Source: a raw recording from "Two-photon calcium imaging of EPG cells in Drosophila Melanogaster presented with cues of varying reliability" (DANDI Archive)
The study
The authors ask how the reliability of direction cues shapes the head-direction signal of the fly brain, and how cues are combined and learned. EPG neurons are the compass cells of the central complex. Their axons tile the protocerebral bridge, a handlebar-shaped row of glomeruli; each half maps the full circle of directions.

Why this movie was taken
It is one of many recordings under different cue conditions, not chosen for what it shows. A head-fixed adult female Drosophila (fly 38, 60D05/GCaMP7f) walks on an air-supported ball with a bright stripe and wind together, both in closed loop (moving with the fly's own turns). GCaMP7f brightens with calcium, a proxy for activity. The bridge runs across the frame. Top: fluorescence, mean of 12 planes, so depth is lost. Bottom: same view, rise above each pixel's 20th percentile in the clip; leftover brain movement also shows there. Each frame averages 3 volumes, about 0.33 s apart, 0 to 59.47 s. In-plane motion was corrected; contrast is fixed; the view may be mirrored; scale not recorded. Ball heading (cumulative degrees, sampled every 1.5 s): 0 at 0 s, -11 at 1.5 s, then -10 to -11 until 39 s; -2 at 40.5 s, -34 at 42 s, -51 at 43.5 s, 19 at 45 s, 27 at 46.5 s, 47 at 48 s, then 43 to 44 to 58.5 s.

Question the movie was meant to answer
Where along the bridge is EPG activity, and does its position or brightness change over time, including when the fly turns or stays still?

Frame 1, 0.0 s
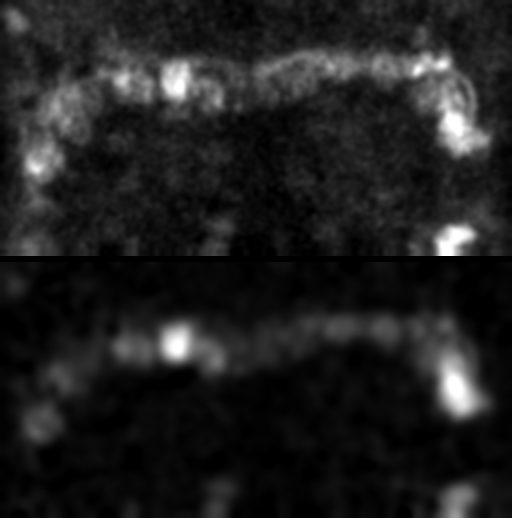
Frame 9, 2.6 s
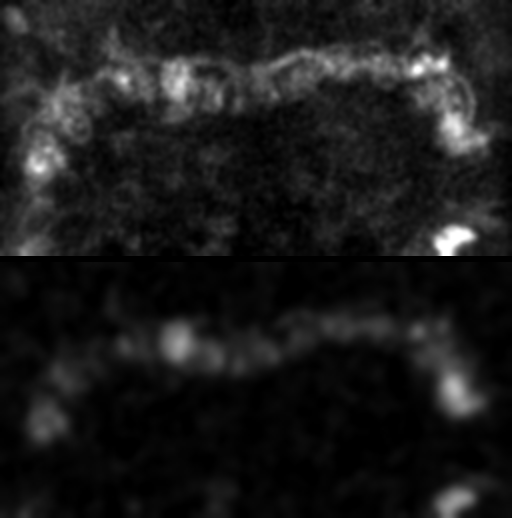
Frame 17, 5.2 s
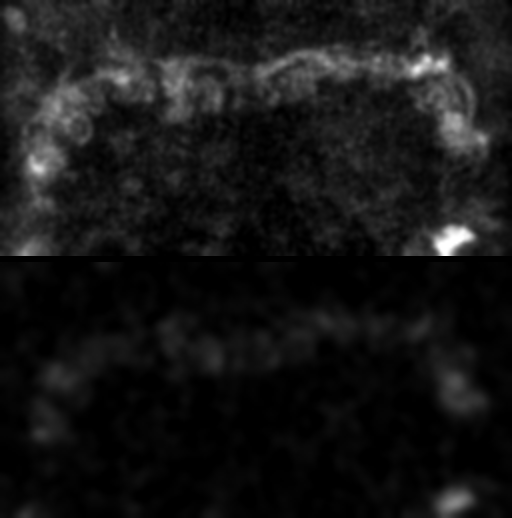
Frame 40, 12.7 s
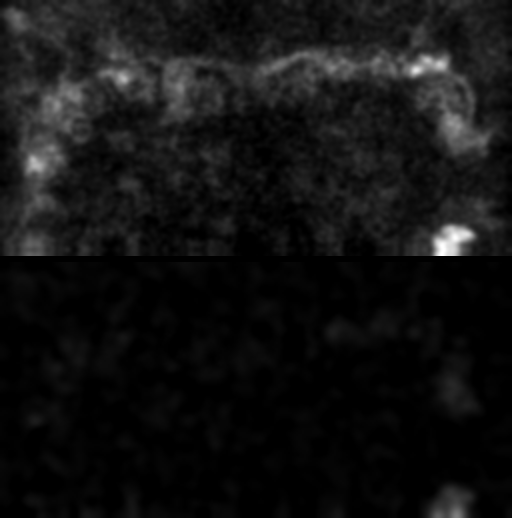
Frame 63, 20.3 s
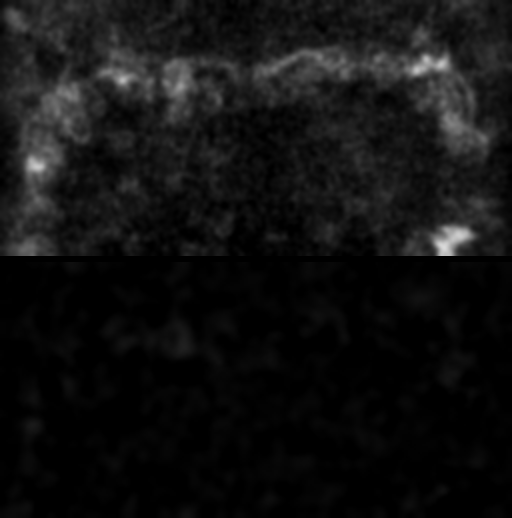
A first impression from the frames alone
The bump outruns the ball in several segments, including small and opposite turns, so a high travel ratio is possible and not only one re-anchoring. Seen: the bump settles about three glomeruli from its pre-turn place (near 140 degrees at about 45 degrees per glomerulus) for a net ball turn of about 54. The excess is not limited to the last swing. The bump re-emerges at 40.2 s half to one glomerulus toward the midline in the first half after a net ball change of only about 10 degrees, in the same sense as the later negative turn. It then steps one to two glomeruli for about 32 sampled degrees at 42.2 s. Inference: excess travel in both directions suggests a scale mismatch between ball and compass, or a ball record that misses turning, as well as a single new offset. A pure gain does not explain the large advance at 45 to 46.5 s, when sampled heading changes by only 8 degrees.

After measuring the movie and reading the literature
Fly compass shifts once, not a doubled scale
In one walking fly the compass signal moved about 178 degrees along its brain map while sampled ball heading changed by only about 47 degrees; the earlier turns fit ordinary one-to-one tracking, and most of the surplus appeared within about two to three seconds of one turn, so a one-off shift is needed even if the scale was also somewhat high.

The test that would settle this, full-rate yaw against delivered stripe and wind angles, could not be run; heading is known only every 1.5 s.

The compass bump of fly 38 ends much further from its starting place than the ball turned. Between re-emergence at 40.3 s and rest at 50 s it moves -178 deg (-182 to -160) while the ball nets +47, in 18 of 18 analysis variants and both bridge copies. Image motion is below half a pixel, and averaging planes or volumes could blur the path but not move both copies four glomeruli.

The claim that several segments outrun the ball does not hold. A gain fitted only to 40-45 s, including the opposite turn, is 1.10 (0.90-1.30): raw ratios above 1 there are accounted for by lag and sparse sampling. The 0-to-40 s step spans a period when the bump is too dim to localise, and the copies give 62 and 21 deg for it.

What remains is one event. Gain 1 plus a step beats any constant gain in 18 of 18 variants (step about -121 deg, -131 to -104), and gain alone never wins. However, a step plus a raised gain of 1.2-2.0 has the lowest AIC in 12 of 18, by a median of 2, so a moderately high ratio is not excluded. The variants share one dataset and are not independent. The suddenness also depends on lag: 1 of 14, 2 of 12 and 0 of 12 intervals show a large bump move on little ball motion at lags of 0, 0.4 and 0.8 s.

Across the five other movies, one fly (44) shows a slope of 1.4-2.9 and three are near 1 by the increment estimator, although that estimator reads low and fly 31 has one swing near 2. A shared factor of 2 is unlikely; a modest shared excess is possible. The same fly's other clip offers little support for repeated shifts: 0-1 of 11-16 well-localised intervals, with a larger excursion only while the bump is dim or two-lobed.

Best reading: one offset shift as the fly resumed turning after long immobility. Its cause, such as re-anchoring of a stale bump to the cues, is untested, and lost ball tracking is possible. An imposed +/-120 deg cue shift is unlikely, because the 800 s recording matches the paper's shift-free protocol.

The source paper quantifies offset variance and block-to-block offset changes; I found no per-turn gain and not this event. The nearest opened paper, PMC5440168, plots bump against heading change per turn and saw large moves on small turns with weakened bumps. This adds one example of offset instability in an unmanipulated fly.

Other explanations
1. Constant high gain alone: about 3%. Lowest AIC in 0 of 18 variants; early gain is 1.10.

2. Raised gain (1.2-2.0) plus a smaller step: about 30%. Lowest AIC in 12 of 18, by a median of 2 over step alone, so the two are not separable. Fly 44 shows that a ratio near 2 can occur (slope 1.4-2.9, r 0.85-0.90), but its bridge is patchy and its scale uncertain. Against: gain 1.10 over 40-45 s.

3. Ball record misses turning (FicTrac error): about 12%. Sparse sampling and smoothing can hide excursions but not a lasting mismatch of 120-130 deg, and a 360-deg unwrapping error does not match. Tracking loss is untestable here. FicTrac yaw drives the stripe, so the stripe would also under-turn.

4. Imposed +/-120 deg cue shift: under 3%. The size matches, but those shifts belong to a 45-min protocol; this recording is 7345 volumes at 9.18 Hz (800 s), matching the shift-free Fig. 5 block.

5. Projection, averaging or image artefact: under 5%. Averaging 12 planes and 3 volumes can broaden and skew the bump and blur a fast hop into a sweep. It cannot make both copies settle about 180 deg (four glomeruli) away; image shift is under 0.5 px. Uneven glomeruli and the assumed 45 deg spacing give the L/R spread. The clip is one 60 s excerpt chosen for much turning, so it says nothing about frequency, and 1.5 s ball sampling can create the apparent early outrunning.

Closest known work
Nearest opened: PMC5440168 (passages) plots change in EPG bump (PVA) against change in heading per turn with fitted slopes, and reports dramatic bump moves during small turns when P-EN output is blocked and the bump is weak. Same: bump outruns small turns. Differs: genetic silencing, many turns, full-rate heading.

PMC12321575 (opened): same data; offset variability and cue-driven offset changes reported; a single spontaneous shift after rest not found in what I read.

PMC9286743 (passages): model of integration gain near 1 learned with visual supervision; theory.

PMC9729112 (passages): bump-cue offset; plasticity gated by turning; dopamine manipulation.

PMC10060160 and PMC11065082 (search abstracts only): HD drift and reorientation; gain recalibration theory.

Left as new: only one example, in an unmanipulated fly with two aligned cues, of a lasting offset change on resuming turning after rest. Offset instability itself is known.

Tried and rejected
- Circular-coherence gain scan: best gains 0.8 to 3.05. In the main movie the null from shifted headings reached 1.00, so it is uninformative there; in the same fly's other clip the fit (0.73) is below its null (0.89).
- Phase during quiescence: noise, discarded.
- Slope of 1.5 s increments: on synthetic bumps a true gain of 1 reads 0.78-0.85 and 2 reads 1.5-1.7; it aliases at 2.5 for flies 31 and 37. Supporting evidence only. In the main movie it gives 1.01-1.20, partly because large excess intervals are few. Against near-unity in other flies: fly 31's unwrapped trace has one large swing with a ratio near 2 and its coherence peak is 1.35; fly 37's is 1.65.
- Common factor-of-2 record error: rejected as a single factor because slopes differ among flies; a modest shared excess of 1.2-1.3 is not excluded.
- My earlier statement that the same fly's other clip shows fast relocations: narrowed after counting (0-1 of 11-16 localised intervals).
- Peak-bin tracking: jumps between bright glomeruli, a check only.

